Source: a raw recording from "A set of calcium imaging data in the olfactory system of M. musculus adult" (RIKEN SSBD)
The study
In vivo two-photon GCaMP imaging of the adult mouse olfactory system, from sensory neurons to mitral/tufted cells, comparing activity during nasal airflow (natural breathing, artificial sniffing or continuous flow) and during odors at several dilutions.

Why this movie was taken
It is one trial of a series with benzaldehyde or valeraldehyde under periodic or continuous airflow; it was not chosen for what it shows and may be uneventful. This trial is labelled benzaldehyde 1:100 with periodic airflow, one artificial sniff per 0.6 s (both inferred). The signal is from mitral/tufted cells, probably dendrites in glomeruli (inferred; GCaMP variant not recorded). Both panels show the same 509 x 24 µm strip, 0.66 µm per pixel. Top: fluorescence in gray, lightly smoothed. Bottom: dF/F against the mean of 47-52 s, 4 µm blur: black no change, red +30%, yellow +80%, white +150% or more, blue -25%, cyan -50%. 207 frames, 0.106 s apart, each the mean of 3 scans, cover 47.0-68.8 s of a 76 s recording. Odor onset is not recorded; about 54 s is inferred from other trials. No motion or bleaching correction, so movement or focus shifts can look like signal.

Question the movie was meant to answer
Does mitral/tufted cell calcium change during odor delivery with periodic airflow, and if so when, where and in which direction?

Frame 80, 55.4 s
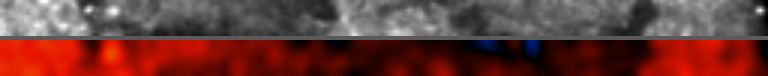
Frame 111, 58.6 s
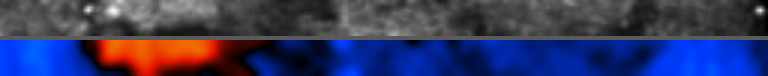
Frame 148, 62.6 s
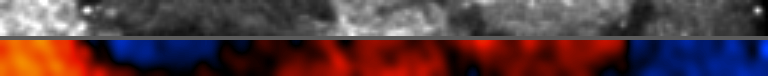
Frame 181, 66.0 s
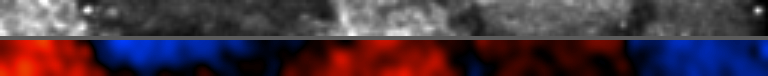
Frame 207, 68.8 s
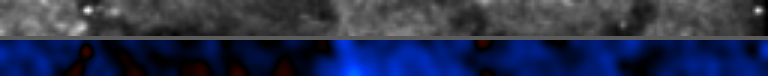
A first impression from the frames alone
The suppressed glomeruli rebound while the excited glomerulus is still active. Seen: at 60.7 s the end (about +50%), central and neighbour (about +25%) glomeruli are already far above their means, while the responder is still giving its last strong pulse. The responder falls below its mean only by 61.2-61.3 s. If its activity drove the suppression through lateral inhibition, release should follow its fall, not precede it. Inference: receptor antagonism ending, inhibition driven by glomeruli outside the strip, or one unusually strong airflow pulse at the valve switch. The farthest glomerulus stays near -30%, so a uniform brightening is unlikely. A tissue shift of about a micrometre at 60.4 s is a caveat.

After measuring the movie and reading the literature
Silenced glomeruli recover before the excited one stops
In two of two benzaldehyde trials with artificial sniffing, three smell-processing regions that the odor had dampened sprang back in the sniff at odor end, about 0.2-0.4 s before the one strongly excited region had half-faded; why is untested.

Tests that cannot be run come first: there is no clean-air switch, airflow or odor record, sensory-terminal imaging or wide field, so the cause of this rebound is untested. A matched-drive test that could be run was mixed.

Benzaldehyde strongly excites one glomerulus in this strip and dampens the airflow rhythm of others over several sniffs. At odor end the end, central and neighbour glomeruli rise before the responder has half-fallen, in 6 of 6 glomerulus-events over two of two periodic trials, by 0.32-0.37 s (138) and 0.23-0.28 s (139). Thirds of each glomerulus agree. The rise is 0.4-0.8 dF/F above odor-phase peaks, against a pre-odor peak spread of 0.03-0.05. The far glomerulus does not rebound. Registration changes nothing. Averaging three scans limits timing to about 0.1 s, less than these leads.

One correction: the responder's last full pulse peaked about 0.3 s before the rebound peak, which lands on the pre-odor sniff clock (60.76 and 60.86 s). The overlap is the responder's falling side. It is slower than after earlier pulses and not explained by bleed from the end glomerulus, but whether it is leftover odor, an airflow pulse or lingering calcium is unknown.

Does this separate the rebound from lateral inhibition by the responder? Only for the end glomerulus. There, responder drive filtered over 0.1-1 s was at least as high as in 6-7 of 7 earlier odor sniffs, in both trials and at all decay times, while end drive roughly doubled. With unfiltered drive the result depends on the assumed decay. For central the test goes the other way at slower decays (0 of 7 in both trials), as release by a falling responder would give; neighbour is mixed. In 139 the responder also declined during the odor.

The other main rival is the valve switch. Under continuous flow with benzaldehyde (136) all six glomeruli gain a modest pulse then. With valeraldehyde (142, 143) only central rises above odor-phase peaks, and the excited glomerulus falls first. A pure airflow pulse is therefore unlikely to be the whole story, but a contribution cannot be removed.

Nearest opened papers: single-sniff responses to concentration decrements in mitral/tufted cells (PMC6397952), and suppression accompanied by reduced glutamate input (PMC8059884). What remains new within a limited search is the order across glomeruli. The source paper could not be read. Two trials from one field make this a modest lead, not a mechanism.

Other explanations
1. Airflow pulse at the valve switch (about 25% as main cause; a contribution is likelier). For: in 136 all six glomeruli rise (cycle means: end 0.00 to 0.26, central 0.07 to 0.36, far -0.23 to -0.10); the tissue shifts at 60.44 s in both 138 and 139; the responder's own extra signal could be this pulse rather than leftover odor. Against: absent in end and neighbour in both valeraldehyde periodic trials; far does not rise in 138/139; enlarged end rhythm outlasts the switch (0.42 vs 0.33, 0.39 vs 0.32).
2. Lateral inhibition from the visible responder, released as its firing falls (about 20%, raised after). For: central and partly neighbour are compatible at tau 0.25-0.40 s; calcium outlasts firing; thresholded or phase-specific inhibition. Against: end glomerulus with filtered drive, and the responder's undiminished cycle mean.
3. Motion or focus (below 5%). Shift about 0.2 µm; the rise spans glomeruli and stops at the far border.
4. Intermediate concentration excites and high concentration suppresses, giving bursts at onset and offset (a variant of the main account, not excluded; onset bursts in 138, 139 and 136).

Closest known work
Nearest opened: PMC6397952 (passages): M/T cells signalling concentration decrements within a single sniff, like OFF cells. Same: increase in the first sniff after odor falls. Differs: spikes; no order relative to an excited glomerulus in the passages read.
PMC8059884 (opened, passages): suppressive M/T calcium nearly always accompanied by suppressed glutamate, little evidence for lateral inhibition. Same: suppression not explained by excited neighbours. Differs: glutamate measured, no offset-order test in the passages read.
PMC7335155 (opened, passages): antagonism in sensory neurons; mixtures, not airflow activity.
PMC13116878 (opened, passages): airflow-driven basal glomerular activity; no offset rebound in the passages read.
PMC11908152 (opened): no match for rebound or offset.
PMC3578271 (not opened; abstract): juxtaglomerular offset responses. PMC6367436 (not opened; abstract): sparse lateral inhibition among M/T cells.
LEFT AS NEW: only the order, suppressed glomeruli rising before the excited one has half-fallen, in two trials of one field.

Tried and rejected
Motion: registration changes nothing. End-to-responder bleed: slope 0.04-0.12, too small. Overlap as ordinary decay only: the last pulse falls slower than earlier ones, though the slower fall's source is unknown. Sniff-clock reset by the valve: not needed. Common switch pulse as sole cause: weakened by valeraldehyde, not excluded (136). My earlier claim that matched responder drive argues against proportional inhibition in general: withdrawn; a check supports it for the end glomerulus only. My earlier 'responder roughly steady' holds in 138, not 139. Some printed output of checks was cut off; the missing offset numbers were recomputed in checks.

